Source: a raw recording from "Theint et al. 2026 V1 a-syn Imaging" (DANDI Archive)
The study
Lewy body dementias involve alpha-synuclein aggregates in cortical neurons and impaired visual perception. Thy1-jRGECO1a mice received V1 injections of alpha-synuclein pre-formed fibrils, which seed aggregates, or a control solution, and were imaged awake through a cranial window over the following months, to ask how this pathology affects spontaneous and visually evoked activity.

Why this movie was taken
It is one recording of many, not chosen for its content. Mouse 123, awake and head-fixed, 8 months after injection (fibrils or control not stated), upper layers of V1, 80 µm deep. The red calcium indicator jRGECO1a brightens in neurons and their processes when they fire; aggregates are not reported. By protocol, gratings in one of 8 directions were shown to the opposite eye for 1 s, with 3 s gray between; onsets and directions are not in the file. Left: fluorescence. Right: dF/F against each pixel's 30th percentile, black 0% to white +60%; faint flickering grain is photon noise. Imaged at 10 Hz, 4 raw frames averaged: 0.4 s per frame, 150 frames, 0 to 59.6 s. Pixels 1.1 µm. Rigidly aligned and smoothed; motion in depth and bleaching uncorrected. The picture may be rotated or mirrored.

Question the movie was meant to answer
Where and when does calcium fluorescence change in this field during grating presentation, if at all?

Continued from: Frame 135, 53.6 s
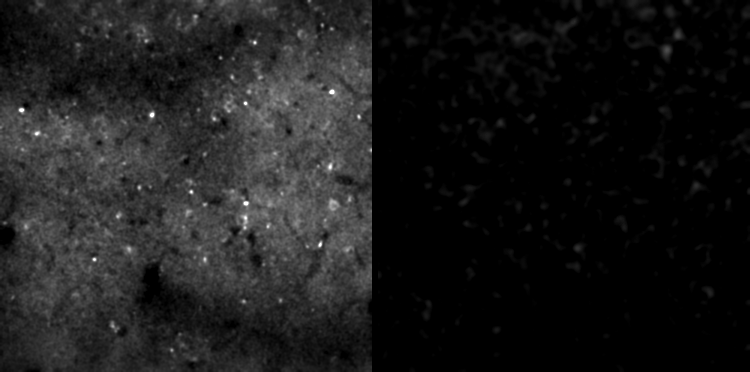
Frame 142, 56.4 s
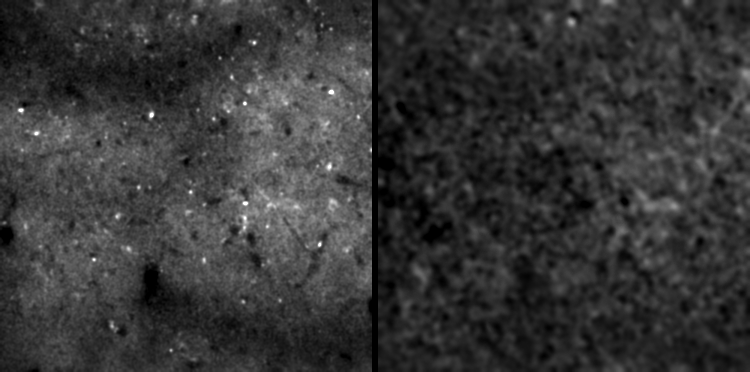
The neurons first fire locally while the shared signal is near its minimum, then the neuropil rises across the field. At 54.0 s two compact sites brighten in the upper right, among ring-shaped profiles; one is the lower-left cell of the adjoining pair that fired at 40.8 s. They stay bright at 54.4 s, as the upper-right ring-shaped cell and a site at the left join, and peak at 54.8 s while the neuropil is still below reference. By 55.2 s only faint traces remain. These are probably cell bodies firing for about a second and then clearing calcium. The ring-shaped cell at the right brightens only weakly at 55.6 s, well below its events at 22.8 and 26.4 s.

The neuropil rises slightly at 55.6 s, mainly in the upper field, sags, then climbs everywhere to 11% by 56.4 s, most at the upper right. The curved process beside the dark gaps and an oblique one near the right edge appear, probably dendrites or axons. Lateral displacement stays below half a pixel throughout, so brain movement does not account for the rise; shared synaptic input, visual or arousal-related, is more likely. The rise lies 12 s after the one at 44.0 to 44.8 s, again near a multiple of the stimulus cycle.

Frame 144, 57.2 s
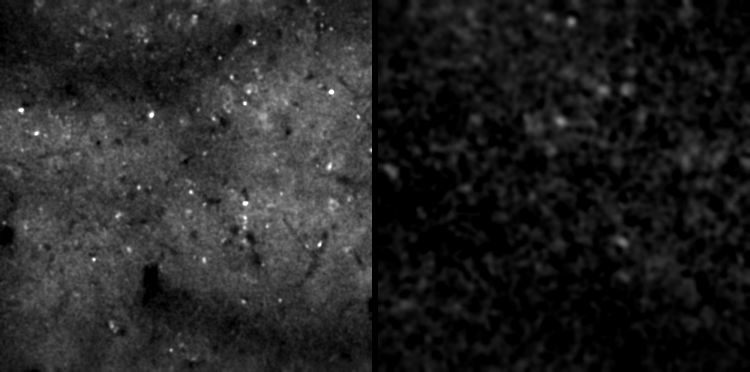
The network loses its shared signal in two steps, from 11% at 56.4 s to 5% at 56.8 s and under 3% by 57.2 s, while a few local sites brighten against the dimmer neuropil. The curved process beside the gaps disappears in the first step and the oblique one is largely lost, a pace that fits thin processes clearing calcium, given the sensor's half-decay of 0.11 to 0.18 s in such mice. The ring-shaped cell in the upper right flares at 56.8 s and is gone by 57.2 s, one of many brief events in this cell.

By 57.2 s a pair of compact sites in the upper right and a third to their left, with a faint thin extension, have lit up, along with one beside the gaps. Ring-shaped profiles are visible near the pair, so these are probably firing cells. They do not coincide with the shared rise, which again shows that single cells and the neuropil are driven partly separately. The neuropil has not reached a true low: it is still slightly above reference. No grating response can be assigned in this short interval.

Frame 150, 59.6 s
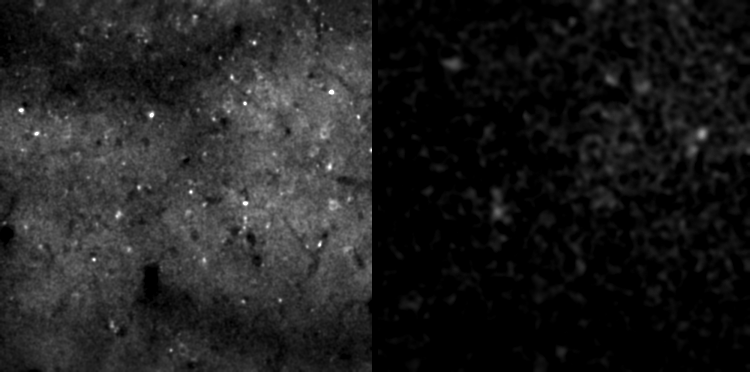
The recording ends as it has run: single cells or dendrites fire locally while the shared signal swings. At 57.6 s a compact site at the lower left flares with thin processes radiating from it, while neuropil elsewhere is low. The processes are largely lost by 58.0 s, the core dims, and a faint trace lingers at 58.4 s. That staggered decay fits a spike burst or dendritic spike, because thin processes usually clear calcium faster. It looks like the 7.6 s event but lies about 20 µm away with differently arranged processes, so it is probably another neuron or branch.

The neuropil rises to 8% at 58.4 s, most in the upper field, then falls to 4% below reference by 59.2 s, over two steps that calcium clearance can explain. A compact spot above the cell beside the gaps flares at 58.4 s and fades. A ring-shaped cell at the lower edge fires at 58.8 s and nearly fades by 59.2 s. By 59.6 s the upper right partly recovers and a pair of compact sites brightens at the right.

Across the minute, the upper-right arbor has been the best candidate for a grating response: its clear events all fall at the same point of a 4 s cycle, and the neuropil tends to rise with it. The onsets are missing, so the link to the gratings is inferred from the period alone.

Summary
Layer 1–2 excitatory neurons of V1 receive synaptic input. Their spikes and dendritic depolarization let calcium in, brightening jRGECO1a until the calcium is cleared. From near rest at 0 s, two kinds of signal followed.

Local events were brief and staggered. A site with radiating processes flared at 7.6 s. A forked one lit at 19.2 and 23.6 s, and the right-hand ring-shaped cell, probably a pyramidal soma, at 22.8 and 26.4 s. Others lit at 38.8–39.2, 54.0–54.8 and 57.6 s. A branched arbor in the upper right was active near 0.8, 4.4, 8.8, 12.4, 20.4, 28.8 and 44.8 s. Most events faded over 0.4–1.2 s.

The neuropil, made of many unresolved axons and dendrites, rose and fell together, with highs of 9–17% near 4.0, 12.8, 20.4, 23.6, 32.4, 44.0 and 56.4 s and lows near 13.6, 21.6, 25.2, 33.2, 41.2, 51.2 and 59.2 s. Many drops took 0.4 s. The sensor half-decays in 0.11–0.18 s in V1 of Thy1-jRGECO1a mice [PMC6181368], so clearance can explain them. Lateral shifts stayed below half a pixel, and puncta and most vessel outlines changed no more during drops than at other times, so movement is not the main cause, though slight depth shifts are not excluded. No lasting trend was evident.

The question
The movie largely shows where and when fluorescence changes: at scattered cells and processes, mainly in the upper right, beside the dark gaps and at the lower left, and across the neuropil. At 20.4 s and 32.4 s the ring-shaped cell beside the gaps stands out in both panels. At 51.2 s the field is nearly silent.

It also gives indirect evidence of a grating response. The arbor's clear events, in 7 of 15 cycles, all peak at the same point of a 4 s cycle, the stimulus period, and a few other small sites share it. The neuropil follows more loosely: it was higher at that point than 0.8 s later in 12 of 15 cycles (about 1–2% chance level). Sites this strongly locked appear at no other tested period from 2.8 to 5.2 s, and not in a spontaneous recording from the same mouse at 40 µm. Grating-evoked neuropil responses are known in mouse V1 [PMC5519560]. Onsets and directions are missing, so delay and tuning cannot be read, and many events do not follow the cycle. Nothing here reveals fibril or control treatment.

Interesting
1. Two lower-left sites about 20 µm apart flare at 7.6 and 57.6 s, and in both the processes fade before the core. Thin dendrites may clear calcium faster. They are probably different neurons or branches. Moderately sure of local events, unsure of their identity. Faster volumetric imaging with sparse labelling would test this.

2. Adjoining ring-shaped cells in the upper right change in opposite directions at 40.4–40.8 s. Neighbours may have different inputs, as mouse V1's largely mixed orientation preferences suggest [PMC4974656]; slight tilt could mimic this. Low confidence. Many timed grating repeats and a calcium-insensitive second fluorophore would separate these.

3. Compact puncta stay bright throughout, even when the neuropil is low. They may be lysosomal jRGECO1a, known in these mice [PMC6181368], or lipofuscin, perhaps age-related. Fairly sure they are not activity, unsure of their content. Emission spectra, unlabelled littermates and post-mortem LAMP1 and phospho-alpha-synuclein staining, registered to this field, would identify them and check any link to pathology.

